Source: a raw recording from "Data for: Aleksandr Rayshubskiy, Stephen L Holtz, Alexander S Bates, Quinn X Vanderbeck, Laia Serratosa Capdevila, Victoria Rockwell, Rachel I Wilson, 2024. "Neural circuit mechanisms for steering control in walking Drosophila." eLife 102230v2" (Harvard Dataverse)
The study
The authors study neural circuits for steering in walking Drosophila. This deposit holds 177 two-photon imaging trials of the central complex, from four experimental and four control flies. The collection was apparently made to test the effect of activating P-EN1 neurons on E-PG compass neurons; controls lack the P-EN1 driver. This purpose is inferred from file labels.

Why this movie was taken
It is one trial (25) of experimental fly 23, not chosen for its content. Inferred genotype: GCaMP6f in E-PG neurons, ATP-gated channel P2X2 in P-EN1 neurons. Top: green is channel 1 (inferred GCaMP6f, gamma 0.8), magenta the red detector (source unknown). Bottom: green dF/F of the same field, black-red-yellow-white for 0 to 1.0; baseline is each pixel's 20th percentile, divisor floored in dim areas. 250 frames, 0.2421 s each, 0 to 60.5 s. Inferred pump puffs at 13.0 and 33.8 s, from an unlabelled channel; substance (presumably ATP), dose and site unrecorded. Each frame averages 3 volumes of 16 planes (nominal step 5 µm), so depths overlap. Smoothed, enlarged 1.5x, no motion correction: brain movement can change dF/F. Neuropil not named (possibly ellipsoid body), may leave the field; orientation and scale unknown. Walking not shown.

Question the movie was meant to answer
Does the green signal change over the trial, where and when, and is any change related to the puff times or to movement?

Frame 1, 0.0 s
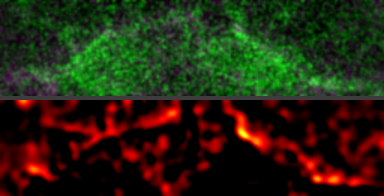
E-PG neurons are the fly's compass cells: each type of wedge arbor fills one sector of the ellipsoid body, and in other work a single bump of E-PG activity circles that ring as the fly turns, held together by recurrent excitation and broad inhibition. P-EN1 neurons receive E-PG input in the protocerebral bridge, combine it with turning signals, and project back to the ellipsoid body offset by a sector, pushing the bump around. Here P-EN1 cells presumably carry P2X2, a cation channel that ATP opens, so a puff should depolarize them and, through them, excite or shift E-PG activity, reported as calcium by GCaMP6f.

Before any puff, E-PG neurites show resting fluorescence in two broad lobes joined by a dimmer middle, probably parts of one neuropil cut off by the field. Neither lobe holds a convincing bump: most of their interior sits near baseline in dF/F. The strongest increases are thin strips along the sloping outer margin of one lobe and its lateral extension, with fainter ones elsewhere. Calcium confined to marginal neurites could do this, but a compass bump should fill a sector, so a slight brain displacement relative to baseline is likelier. The compass therefore appears quiet, or its bump is weak or out of view.

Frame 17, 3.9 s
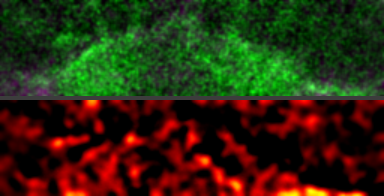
The E-PG neurons show no clear calcium event over these four seconds; the brain seems to have moved while the compass stayed quiet. The marginal strips seen at the start faded by about 1.9 s, leaving only low, scattered dF/F. By 3.9 s new increases lie along the lower field edge, where the lateral extension of one lobe now sits, and along that lobe's inner side, while its outer margin has fallen to baseline. The extension itself sits lower than at 0.0 s, and the nearby red-detector signal has moved with it.

Calcium entry would brighten neurites where they lie, whereas gains on one side of a structure paired with losses on the other are what displacement produces. This strengthens the earlier movement reading. A weak bump drifting between sectors cannot be excluded, but none fills a sector here. With the first puff still nine seconds away, P2X2 activation is not a candidate, so this flicker sets the background any response must exceed.

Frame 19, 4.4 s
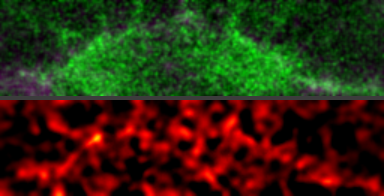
The brain seems to spring back from its lower position, while the E-PG neurons again show no clear calcium event. The strong dF/F along the lower field edge persists at 4.1 s, then is largely gone by 4.4 s. Over that last step the lateral extension returns upward, leaving only a modest strip along its new course, and the overlapping red-detector signal rises with it. On the opposite lobe, a small increase appears along the sloping outer margin, much as at 0.0 s.

GCaMP6f would more likely dim in place, and usually leave some residual signal after a quarter of a second; here the tissue itself relocates, which strengthens the movement reading. Muscle contraction or walking could tug the brain this way, but neither is recorded. The weak mottling across both lobes and the dimmer middle changes from frame to frame and fills no sector, so a faint bump remains possible but unsupported.

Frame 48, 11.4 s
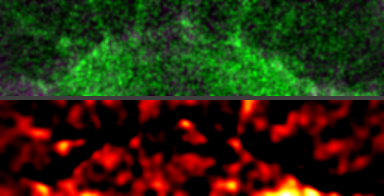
The brain swings repeatedly over these seven seconds, while the E-PG compass neurons show no convincing calcium event. It overshoots upward at 4.6 s, dips at about 6.1 s, then climbs by 7.0 s to its highest position so far before settling by about 8 s. With each rise, dF/F lights narrow strips along the outer margins of both lobes and the lateral extension, as at 0.0 s; by 9.0 to 10.2 s only scattered mottling remains. At 11.4 s the lobe margins, the fine processes above them and the lateral extension all sit lower; dF/F falls along the vacated margins and climbs sharply at the lower edge, where one lobe meets its extension.

This is the 3.9 s pattern again, so the tissue seems to shift between recurring positions, perhaps through muscle contraction or walking. A bump entering from beyond the field could also brighten that edge, but would not lower the anatomy with it. The first puff is still 1.6 s away, so P-EN1 activation cannot explain this, and a similar edge signal after it would not by itself indicate an E-PG response.

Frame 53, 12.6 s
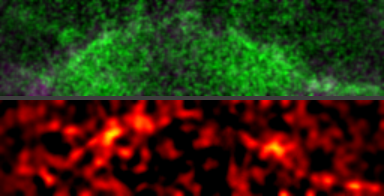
The brain climbs back from its low position in stages, and the E-PG neurons still show no convincing calcium event. The strong dF/F at the lower edge of one lobe persists at 11.7 s, shrinks toward the lateral extension by 11.9 s, and is mostly gone by 12.1 s, although a thin strip lingers at 12.4 s. Meanwhile the extension and its overlapping red-detector signal rise back into the field, more slowly than in the quick return at 4.4 s.

At 12.6 s dF/F increases along the outer margins of both lobes and the raised extension, as expected if tissue now covers ground that is usually dimmer. Two patches brightening together could also be weak E-PG activity, particularly if this were the protocerebral bridge, where E-PG cells carry paired bumps, but they appear in a single frame and fill no sector. They also precede the 13.0 s puff, so P2X2 activation cannot be their cause; marginal signal is already raised as the puff approaches.

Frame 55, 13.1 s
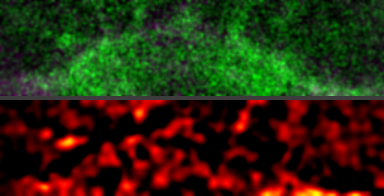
E-PG neurons show no convincing calcium response as the inferred 13.0 s puff begins; the brain appears to be sinking again. The paired marginal patches of 12.6 s are largely gone by 12.9 s as the brain returns to its usual height, supporting displacement over a compass bump, since GCaMP6f calcium signals would usually decay more slowly. Meanwhile dF/F rises at the lower edge where one lobe meets its extension, and this strengthens by 13.1 s as the extension sits clearly lower. Beside the opposite lobe, a small bright neurite profile also drops, and a new compact dF/F spot appears at its lowered position.

The clear part of this descent coincides with the puff, so puff pressure or a startled movement could have contributed, although similar drops at 3.9 and 11.4 s came without one. At 13.1 s, ATP would probably have had little time to reach P-EN1 cells, open P2X2 and drive enough E-PG calcium to detect. The lack of a sector-wide rise therefore does not yet argue against P-EN1 activation.

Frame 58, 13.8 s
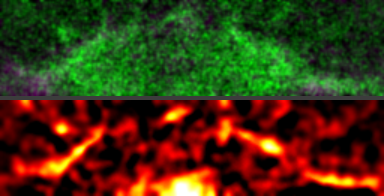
E-PG neurons now show the first credible calcium rise of the trial, beginning within half a second of the inferred puff. A weak increase at the lower edge of the dim middle, between the lobes, appears at 13.4 s, becomes intense by 13.6 s and broadens by 13.8 s, while the raw GCaMP6f signal there more than doubles. The brain moves strongly at the same time, reaching its lowest position so far at 13.4 s and then swinging up past rest by 13.8 s. Displacement alone still fits poorly, because earlier low and high positions brought no such patch, and the patch grows in place through the whole swing.

P2X2 opening in P-EN1 cells, followed by excitation of E-PG arbors, could produce this delay and local rise. The red-detector signal there does not rise with it, so leaked fluorescence from the puff is unlikely. A spontaneous or turn-driven bump, or a depth shift bringing brighter tissue into the imaged planes, remains possible, and the patch is cut off by the field.

By contrast, the thin strips along both lobe margins and the lateral extension appear only at 13.8 s, as the extension and the small neurite profile sit high. They repeat the pre-puff pattern and probably reflect movement.

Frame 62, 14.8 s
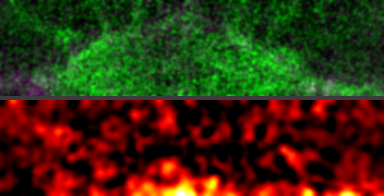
E-PG neurons keep the local calcium rise at the lower edge of the dim middle, but it now weakens. It stays strong through 14.3 s, narrowing by then, and drops to about half by 14.6 s; at 14.8 s a patchier signal remains in the same place. Meanwhile the strips along both lobe margins and the extension halve and mostly disappear by 14.3 s as the brain settles. The brain is back near its usual position from 14.1 s on, so neither the patch's persistence nor its decline comes from tissue sliding in or out of view. This strengthens the view that the patch is calcium, while the strips are movement.

GCaMP6f usually decays within a few hundred milliseconds, so persistence for over a second would imply continued E-PG activity, perhaps from lingering ATP on P-EN1 cells or recurrent excitation. The patch does not travel into either lobe, so no bump shift is visible. New spots along the lower edge beside one lobe at 14.8 s are weak and could be noise or faint spread. A spontaneous bump also remains possible.

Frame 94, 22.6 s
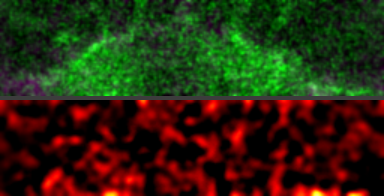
E-PG neurons in the dim middle stay active for several more seconds and return to baseline only near the end of this interval, so the rise after the inferred puff is transient but has a long tail. The lower-edge signal averages about 45% above baseline from 15 to 18 s, less than half its peak, slips through about a third near 19 s and is close to its pre-puff level after 21 s. This outlasts indicator decay many times over. It would fit P2X2 drive from P-EN1 cells waning as ATP clears, or recurrent excitation sustaining a bump after the drive ends; a spontaneous bump could also fade this way.

From about 15 to 18 s the lobe with the lateral extension also brightens weakly, by about 10% on average, while the opposite lobe stays at baseline. The dim tissue beyond that lobe brightens at least as much in proportion, so this is a broad change rather than a filled sector. Faint activity spreading into the lobe is possible, but scattered light or a small depth shift would do the same. The edge signals along the extension at 18.0 and 19.9 s accompany brief drops of the brain and more likely reflect movement.

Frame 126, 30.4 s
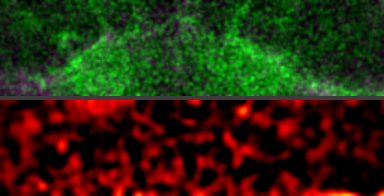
The E-PG neurons stay quiet for these eight seconds, with no return of the calcium rise in the dim middle and no bump filling a sector of either lobe. Weak dF/F mottling inside the lobes rearranges between views, as expected from noise in resting GCaMP6f signal. The earlier rise therefore remains the only credible calcium event so far, which fits a transient puff response but cannot exclude a spontaneous bump that has left the field.

The recurring change is again at the lower edge, along the lateral extension: dF/F is high there until 26.5 s, nearly absent at 27.7 and 29.2 s, and back at 30.4 s as the extension sits lower. This fits small brain displacements. A broad, weak rise above the opposite lobe at 30.4 s lies in dim tissue, where small fluctuations or movement could produce it, so it is not good evidence for E-PG activity. With the second puff 3.4 s away, the compass looks near its resting baseline.

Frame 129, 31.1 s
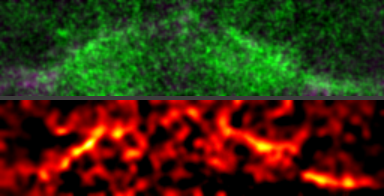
The brain rises again, while the E-PG neurons show no convincing calcium event. At 30.6 s dF/F still hugs the lower edge along the lateral extension. By 30.9 s that signal has largely gone and a strip lights one lobe's outer margin. By 31.1 s strips follow both margins and the extension, which now sits higher, as does the small neurite profile beside the opposite lobe.

Bright tissue moving over normally dimmer ground explains these narrow gains, with dF/F near baseline just below the extension. The lobe next to the extension also brightens weakly inside its margin, so some E-PG activity there remains possible, but no bump fills a sector. The margins not brightening together suggests a slight tilt or uneven shift, though noise could do the same.

This high position again brings no strong patch in the dim middle, which modestly supports the 13.6 s rise as calcium. The second puff is still 2.7 s away, so ATP cannot be responsible.

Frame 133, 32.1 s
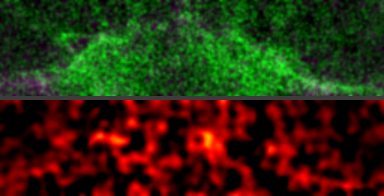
The brain peaks at its high position at 31.3 s and then settles step by step, while the E-PG neurons show no convincing calcium event. The paired marginal strips and the extension strip are strongest at 31.3 s, weaken by 31.6 s as the tissue comes down, and persist faintly at 31.8 s. They largely vanish by 32.1 s, when the extension and the small neurite profile beside the opposite lobe are back near their usual height. The strips thus follow brain height frame by frame, which fits displacement better than calcium clearance.

The strips lasted about a second, so persistence alone cannot identify E-PG activity; the case for the 13.6 s patch rests more on its place and on its absence at other times when the brain sat equally high or low. At 32.1 s a small dF/F spot appears on the inner side of the lobe nearer the extension, but it resembles other brief spots and fills no sector. The compass is thus near baseline again, 1.7 s before the second puff.

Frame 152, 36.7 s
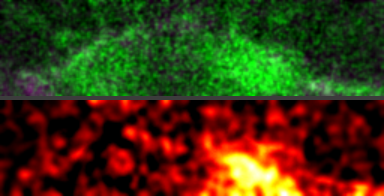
E-PG neurons now show the trial's clearest compass-like activity: by 36.7 s GCaMP6f brightens throughout much of the lobe nearest the lateral extension, by well over half in its lower part, while the opposite lobe stays near baseline. The extension and outer margin hardly move, so displacement cannot readily explain this sector-like rise.

It follows a smaller event. After a brief rise of the brain at 32.8 s, the tissue lies still, and at 34.3 s, about half a second after the second inferred puff, strong dF/F appears at the lower edge of the dim middle, where the first puff was followed by a similar patch. It peaks at 34.5 to 34.7 s, weakens by 35.2 s and is nearly gone by 36.0 s. The brain keeps its position throughout, so this patch owes nothing to in-plane movement, and the repeat in place and timing strengthens a puff-linked reading, probably P2X2 drive through P-EN1 cells. A shift in depth cannot be excluded.

The lobe rise starts about 2.6 s after the puff, late for a direct effect. It could be a bump that P-EN1 input had displaced returning to its own heading, or a turn. Continuous travel from the middle is not visible, and the route may lie outside the field.

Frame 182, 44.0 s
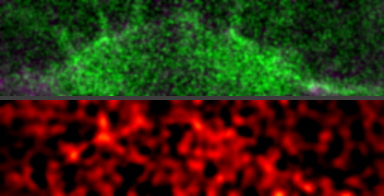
E-PG neurons keep one lobe active for more than five seconds after the 36.7 s rise, rally once, then fall silent. The lobe nearest the extension weakens from its 36.7 to 37.2 s peak to about a third above baseline by 38 to 39 s, then GCaMP6f brightens again through its interior at 39.6 to 39.9 s, almost to the earlier height in its upper part. It declines again through 41.8 s and falls close to baseline by about 42.4 s, leaving only a faint excess. This far outlasts indicator decay, so these cells probably kept firing, and the second rise suggests renewed drive rather than a simple decay, whether from recurrent excitation, a turn or a change in walking.

The activity stays roughly in place and does not enter the opposite lobe, so no rotation is visible. Bump amplitude may have dropped; in other work it grows with forward walking speed [PMC5440168]. The bump may also have left the imaged volume.

Brain movement overlaps this decline: strips along both margins and the extension strengthen at 39.1 s, when the brain sits highest, weaken by 40.3 s and return at 41.5 s. The lobe's second peak comes after 39.1 s, as the brain descends, so movement does not explain it. Its link to the puff remains uncertain.

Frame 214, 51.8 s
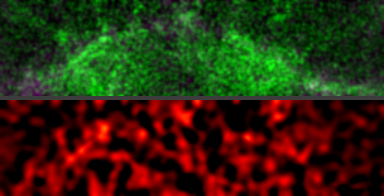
The E-PG neurons finish falling silent: the lobe that was active from 36.7 s keeps a faint excess of about a tenth above baseline until roughly 45.5 s, seen as weak spots at 45.2 s, and then stays near baseline for the rest of this interval. No patch returns at the lower edge of the dim middle. The weak dF/F spots inside both lobes then rearrange from view to view and fill no sector, as expected from noise in resting GCaMP6f signal.

The stronger changes are isolated. A narrow strip on the outer margin of the lobe farther from the extension appears at 49.1 s and is mostly gone by 50.5 s, when the brain dips for a single frame and dF/F instead rises along the lower edge at the extension. That edge signal is absent by 51.8 s. This again resembles brain displacement, although brief calcium in marginal neurites cannot be excluded.

With 18 s elapsed since the second puff, the quiet fits P-EN1 drive having ended. It does not show that the puff caused the earlier lobe rise, and a bump could still lie outside the imaged tissue.

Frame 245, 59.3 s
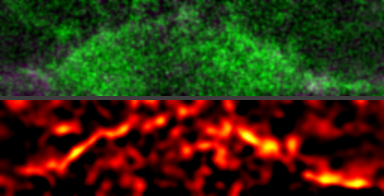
The brain rides up to its high position once more near the end of the trial, while the E-PG neurons show no convincing calcium event. Through 58.1 s the lobes carry only shifting weak dF/F, apart from a brief edge signal at the extension at 54.2 s and a strip on the outer margin of the lobe farther from it, strongest at 55.4 s.

By 59.3 s strips follow both outer margins and the extension, which sits higher, as does the small neurite profile beside the opposite lobe. dF/F is near baseline just below the extension, so displaced tissue explains this better than calcium. The lobe nearer the extension also brightens in patches toward its inner side; weak E-PG activity there is possible, but it fills no sector.

At 25.5 s after the second puff, lingering ATP is an unlikely cause. The dim middle's lower edge again stays dark in this high position, which strengthens the view that the patches after both puffs were calcium rather than this recurring movement; the second of them arose while the brain was still, although a depth shift could have gone unseen.

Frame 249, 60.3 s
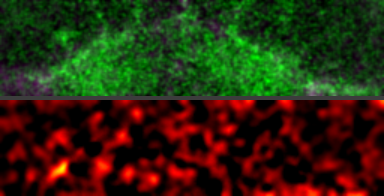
The brain settles from its high position as the trial ends, and the E-PG neurons finish near baseline. The marginal strips stay strong at 59.5 s, weaken first on the lobe nearer the extension by 59.8 s, and leave only a short remnant on the opposite lobe at 60.0 s. By 60.3 s the extension and the small neurite profile sit lower, and only mottling and a small spot at the opposite lobe's outer base remain. The inner patches on the lobe nearer the extension fade with the strips, so they were probably movement too. The uneven loss suggests a slight tilt, though noise could contribute.

Across the trial, the best calcium candidates are the patches in the dim middle within a second of each puff and the later, sustained lobe rise. Two puffs alone could not separate P-EN1 drive from chance, but in two other trials of this fly most puffs were followed by a patch in the same place, and a trial of it without puffs had none. Spontaneous bumps are therefore an unlikely explanation for the patches. P2X2 drive through P-EN1 cells is the likely one, although this trial has no control of its own against an effect of the puff itself.

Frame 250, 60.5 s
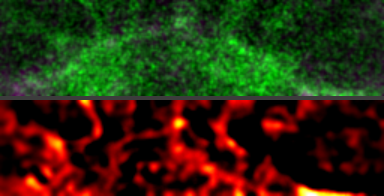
The brain drops and slides sideways in the last frame, so the trial ends with tissue movement; the E-PG neurons still show no convincing calcium event. Within a quarter of a second the lateral extension sinks to the lower edge and dF/F climbs sharply along its new course, while the whole neuropil shifts away from the extension, toward the opposite lobe. The outer margin of the lobe joining the extension therefore falls to baseline, and gains appear along that lobe's inner side and into the dim middle, and near the lowered neurite profile beside the opposite lobe.

This resembles the 3.9 s pattern, seen then without any puff, but with a larger sideways slide. Paired gains and losses along the anatomy fit displacement better than calcium entry. Weak E-PG activity along the inner side remains possible, but it forms thin bands in one frame, fills no sector and cannot be followed further. At 26.7 s after the second puff, P2X2 drive is an unlikely cause.

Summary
E-PG neurons hold the fly's heading as a bump of activity, and P-EN1 neurons push that bump around as the fly turns. ATP-gated P2X2 in P-EN1 cells should let a puff excite this loop. GCaMP6f showed no convincing bump before the first puff; brain displacement probably made the edge and margin strips, as at 3.9, 7.0 and 11.4 s. After the 13.0 s puff, E-PG calcium rose in the dim middle between the lobes from 13.4 s, was strong from 13.6 to 14.3 s, then stayed about 40% above baseline until 19 s and ended near 21 s. A similar patch appeared 0.5 s after the 33.8 s puff and was gone by 36 s. At about 36.5 s the lobe nearest the extension became active; it weakened, rallied at 39.6 to 39.9 s and faded in place by about 42.4 s, with a faint tail to 45.5 s. No bump visibly travelled between lobes. The E-PG neurons then stayed near baseline while the brain kept moving, including at 59.3 and 60.5 s.

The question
Yes: the green signal changes throughout the trial, and two kinds of change can be separated. Most brief changes follow tissue movement: margins gain when the brain rides high (7.0, 31.3, 59.3 s), and the lower edge gains when it sinks (3.9, 11.4, 60.5 s). The dim-middle patches follow each puff within half a second. Comparable high and low positions at other times lack them, aligning the frames does not remove them, the red-detector signal does not rise with them, and the second arose while the brain was still. In two other trials of this fly a patch in the same place followed most puffs (all five that could be tested in trial 19; clear after two of four in trial 22, weak after a third), and its puff-free trial 24 had none. In a control trial lacking the P-EN1 driver, bumps came and went with no consistent response to eight puffs. P-EN1 drive through P2X2 is therefore the likely cause of the patches, although one control trial from one fly, imaged at a different angle, cannot exclude a puff effect without P-EN1. The lobe rise at 36.5 s is calcium, but its link to the puff is unproven; walking is not shown.

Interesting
First, puffs drew activity to one place. P-EN1 input may force the bump to a favoured sector, perhaps where ATP arrives, instead of nudging it from its current heading. In trial 19 an active lobe fell silent as the patch appeared, and in another experimental fly all four puffs moved the bump to a different part of the ring within about a second. Here no bump was visible beforehand, so its starting point is unknown. I am fairly confident of the puff link, less so of the mechanism. Vary puff site and starting bump position, and puff saline and P2X2-lacking controls.

Second, the lobe came on about 2.6 s after the second puff and stayed active for nearly six seconds, far longer than GCaMP6f decay, with a second rise and without visible travel. It may be a displaced bump returning to its heading: the same lobe came back two to four seconds after several puffs in trial 19, and the other fly's bump returned within a few seconds too. But this lobe was also active before puffs there, so a turn or spontaneous change is possible, and no such return followed the first puff here. Recurrent E-PG and P-EN excitation could hold the bump. Record walking and image the whole neuropil, with and without reduced P-EN1 output.

Third, the compass looked silent for most of the trial. In other work the bump persists even when a fly stands still in darkness [PMC9477501], so true silence is doubtful. The bump may have been weak or out of view, or so stationary that the 20th-percentile baseline absorbed it. Motion-correct the volumes, normalise to a calcium-insensitive marker in E-PG cells, and compare raw fluorescence across sectors.

